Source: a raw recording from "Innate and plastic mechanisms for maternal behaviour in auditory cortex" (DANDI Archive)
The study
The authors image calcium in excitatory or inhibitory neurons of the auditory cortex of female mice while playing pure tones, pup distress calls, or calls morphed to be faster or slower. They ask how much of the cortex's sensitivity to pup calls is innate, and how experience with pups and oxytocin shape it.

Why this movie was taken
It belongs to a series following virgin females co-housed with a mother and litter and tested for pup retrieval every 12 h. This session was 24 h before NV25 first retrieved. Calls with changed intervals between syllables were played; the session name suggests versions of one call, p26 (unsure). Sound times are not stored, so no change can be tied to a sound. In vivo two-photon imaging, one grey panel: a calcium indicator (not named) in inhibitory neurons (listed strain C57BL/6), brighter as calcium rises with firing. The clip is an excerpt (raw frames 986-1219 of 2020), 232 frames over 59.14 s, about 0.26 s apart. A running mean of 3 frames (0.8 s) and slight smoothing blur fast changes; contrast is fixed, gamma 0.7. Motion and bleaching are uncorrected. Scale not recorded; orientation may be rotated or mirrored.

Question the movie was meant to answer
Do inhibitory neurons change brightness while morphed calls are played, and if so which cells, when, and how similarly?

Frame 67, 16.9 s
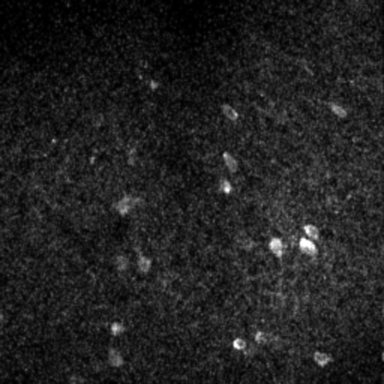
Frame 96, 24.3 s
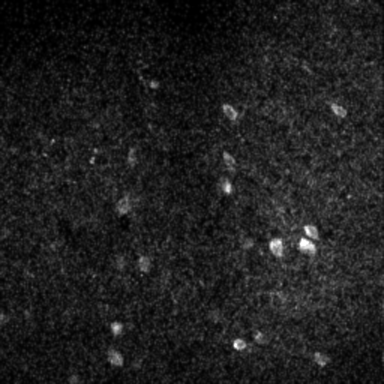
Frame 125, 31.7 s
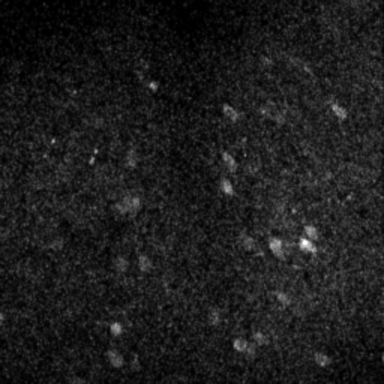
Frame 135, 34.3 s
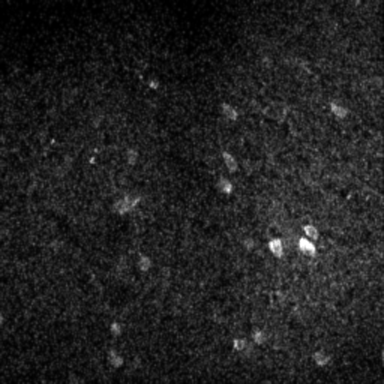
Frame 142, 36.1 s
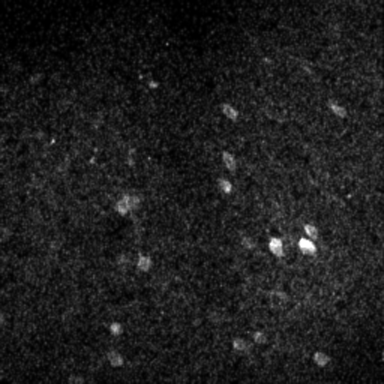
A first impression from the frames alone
Two distant interneurons repeatedly act together, including when the haze hardly changes. Seen: both cells are raised at about 17-23 s and low at about 42 s. Both rise more than fourfold near 44.5 s, net of haze, and both peak again near 52.5 s. Neither rises with the 34.6 s pulse, which strongly lifts the rounded cell and the stacked pair. At 52.5 s the haze hardly changes, so haze leaking into the cell outlines cannot explain that match. Inference: the two may share a selective input, a subtype or a brain-state dependence, forming a small functional group distinct from the cluster. Both lie near the same edge of the field, so a tilt that favours that edge is the main rival. However, their nearest neighbours do not follow them consistently.

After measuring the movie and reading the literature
Two distant inhibitory cells matched in one clip
Two well-separated inhibitory neurons in one mouse's auditory cortex rose and fell together more closely than any of the other 189 cell pairs measured in a one-minute clip, but in neither of two other clips of the same cells were they the closest pair, so a fixed partnership is not shown.

What could not be tested comes first. Sound times, arousal, depth, cell type and the other raw frames are unavailable, so no cause is shown, and the source paper could not be read. The check for a lasting partnership could be run, and it came out mixed.

Cortical inhibitory neurons commonly share slow fluctuations, because arousal, movement and sound reach many of them (established knowledge). The question is whether two cells far apart near the lower edge share something more selective.

The observation holds in this clip. The two cells are high together at 17-23 s, low at 42 s, rise 5.3 and 4.4 fold to peaks at 45.3 and 45.8 s, and rise again at 52.2 and 52.5 s in flat haze; neither joins the 34.6 s pulse. Their correlation of 0.83 is first of 190 pairs, with family-wise p of 0.008 or less. It is not first under every treatment, falling to rank 2-8 in some subsets and filters. Four of five peaks of the right-hand cell match a peak of the left-hand one, but seven of eleven peaks of the left-hand cell are unmatched.

Averaging did not produce it: non-overlapping frames give 0.83. Clipping and haze did not either. The excerpt matters more. It is 59 s of a longer recording, and the pair was noticed because it was the best. Two other clips show the same cells. There the pair is never first: r 0.36 (rank 45) and 0.54 (rank 16). Yet coupling is above chance in both (p 0.007 and 0.003), and in one it reaches 0.67 on fast changes, rank 5. Once haze, shift and quality are removed this is 0.28 and 0.16. The best ten pairs of any clip fall similarly elsewhere, so the decline is what selection predicts.

Tilt is not excluded: removing lower-strip sharpness and shifts lowers r to 0.58, though 0.73 remains on fast changes.

I conclude that the pair shares weak coupling in three of three clips and a close match in one of three, in one mouse. Shared drive common to many cells is the likeliest cause (about 60%); lasting selective coupling remains possible (about 18%). Both are inferred. The nearest opened work reports strong, subtype-dependent interneuron correlation in visual cortex. What is left here is one auditory-cortex example. All raw frames with sound times, arousal and depth would decide it.

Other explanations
1. Lasting selective A-B coupling (shared input or subtype), about 18%. For: residual coupling in both sister clips (mean partial r 0.22-0.28, rank 7-19 of 190), single-pair p mostly below 0.02, matched peaks in 3 of 3 clips. Against: top pair in 1 of 3 clips. The rounded cell and lower stacked cell (E-F) rank 2, 1, 1 by the same unadjusted measure, so a stable pair is detectable; but E-F itself falls to rank 19, 1, 2 after high-pass and covariate removal.

2. Context-dependent coupling set by the calls played, about 12%. For: the three sessions used different sounds. Against: rec_15980780 also used tempo-morphed calls and coupling is weaker. Untested: no sound times.

3. Tilt or focus change at the lower edge, about 9%. For: lower-strip sharpness correlates 0.58 with A, 0.70 with B, though neuropil activity would also raise it; removing strip sharpness and shifts lowers r from 0.83 to 0.58. Against: 0.73 remains on high-passed traces; 0.59 remains after removing the three other edge cells; near 44.5 s A and B rise 4-5 fold, B2 1.7 and A2 2.4 fold. Not excluded without depth.

4. Haze leakage, clipping or averaging, about 1%. Against: neuropil coefficient 0-3 gives r 0.84-0.81; rim masks 0.83; every third frame, which makes the 3-frame means non-overlapping, 0.83 and rank 1.

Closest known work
Nearest, PMC6557841 (passages opened): two-photon imaging in mouse V1 finds strong spontaneous correlation within interneuron types (PV mean 0.56) and two SST subtypes with different coupling and spatial clustering. Same: strongly correlated, separated interneurons. Differs: identified types, V1, many pairs. Left as new: only one example in auditory cortex, in one mouse, of a match that is strong in one clip and weak in two.
PMC9279161 (passages opened): V1 interneurons correlate more within a subclass, type or subtype, and a transcriptomic axis predicts state modulation. Same: the proposed explanation. Differs: types and behaviour were measured.
PMC8376248 (passages opened): more than half of V1 pyramidal ensembles are stable, the rest appear in one session. Same: coactivity present in one session only. Differs: pyramidal ensembles over days.
PMC4725109 (abstract only): factors setting pairwise correlation in cat visual cortex.
PMC8153252 (abstract only): cerebellar Golgi cells share a network-wide slow mode plus differential modes.

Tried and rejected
As sole causes of the main-clip match: haze leakage (neuropil coefficient 0-3); the 44.5 s event (removed); slow decline (10-s high-pass); lateral motion and quality (regressed); clipped pixels (rim masks); overlapping 3-frame means (every third frame); choice of the best of 190 pairs (family-wise nulls). Tilt was weakened, not rejected.
As a cause of the sister-clip drop: noise (split-half reliability at least 0.99). Selection of the best pair was not rejected.
Peak coincidence across pairs: A-B is rank 1, 73, 2 at the lowest threshold and 12, 22, 13 at the middle one in the three clips; combined over all three it ranks 1 of 190 and 4 of 171, over the two sister clips 6 and 12. The highest threshold gave undefined combined scores and is not used.
In my first version I judged the sister clips mainly by family-wise p; for a pair chosen beforehand that is too strict, and single-pair values are now given.

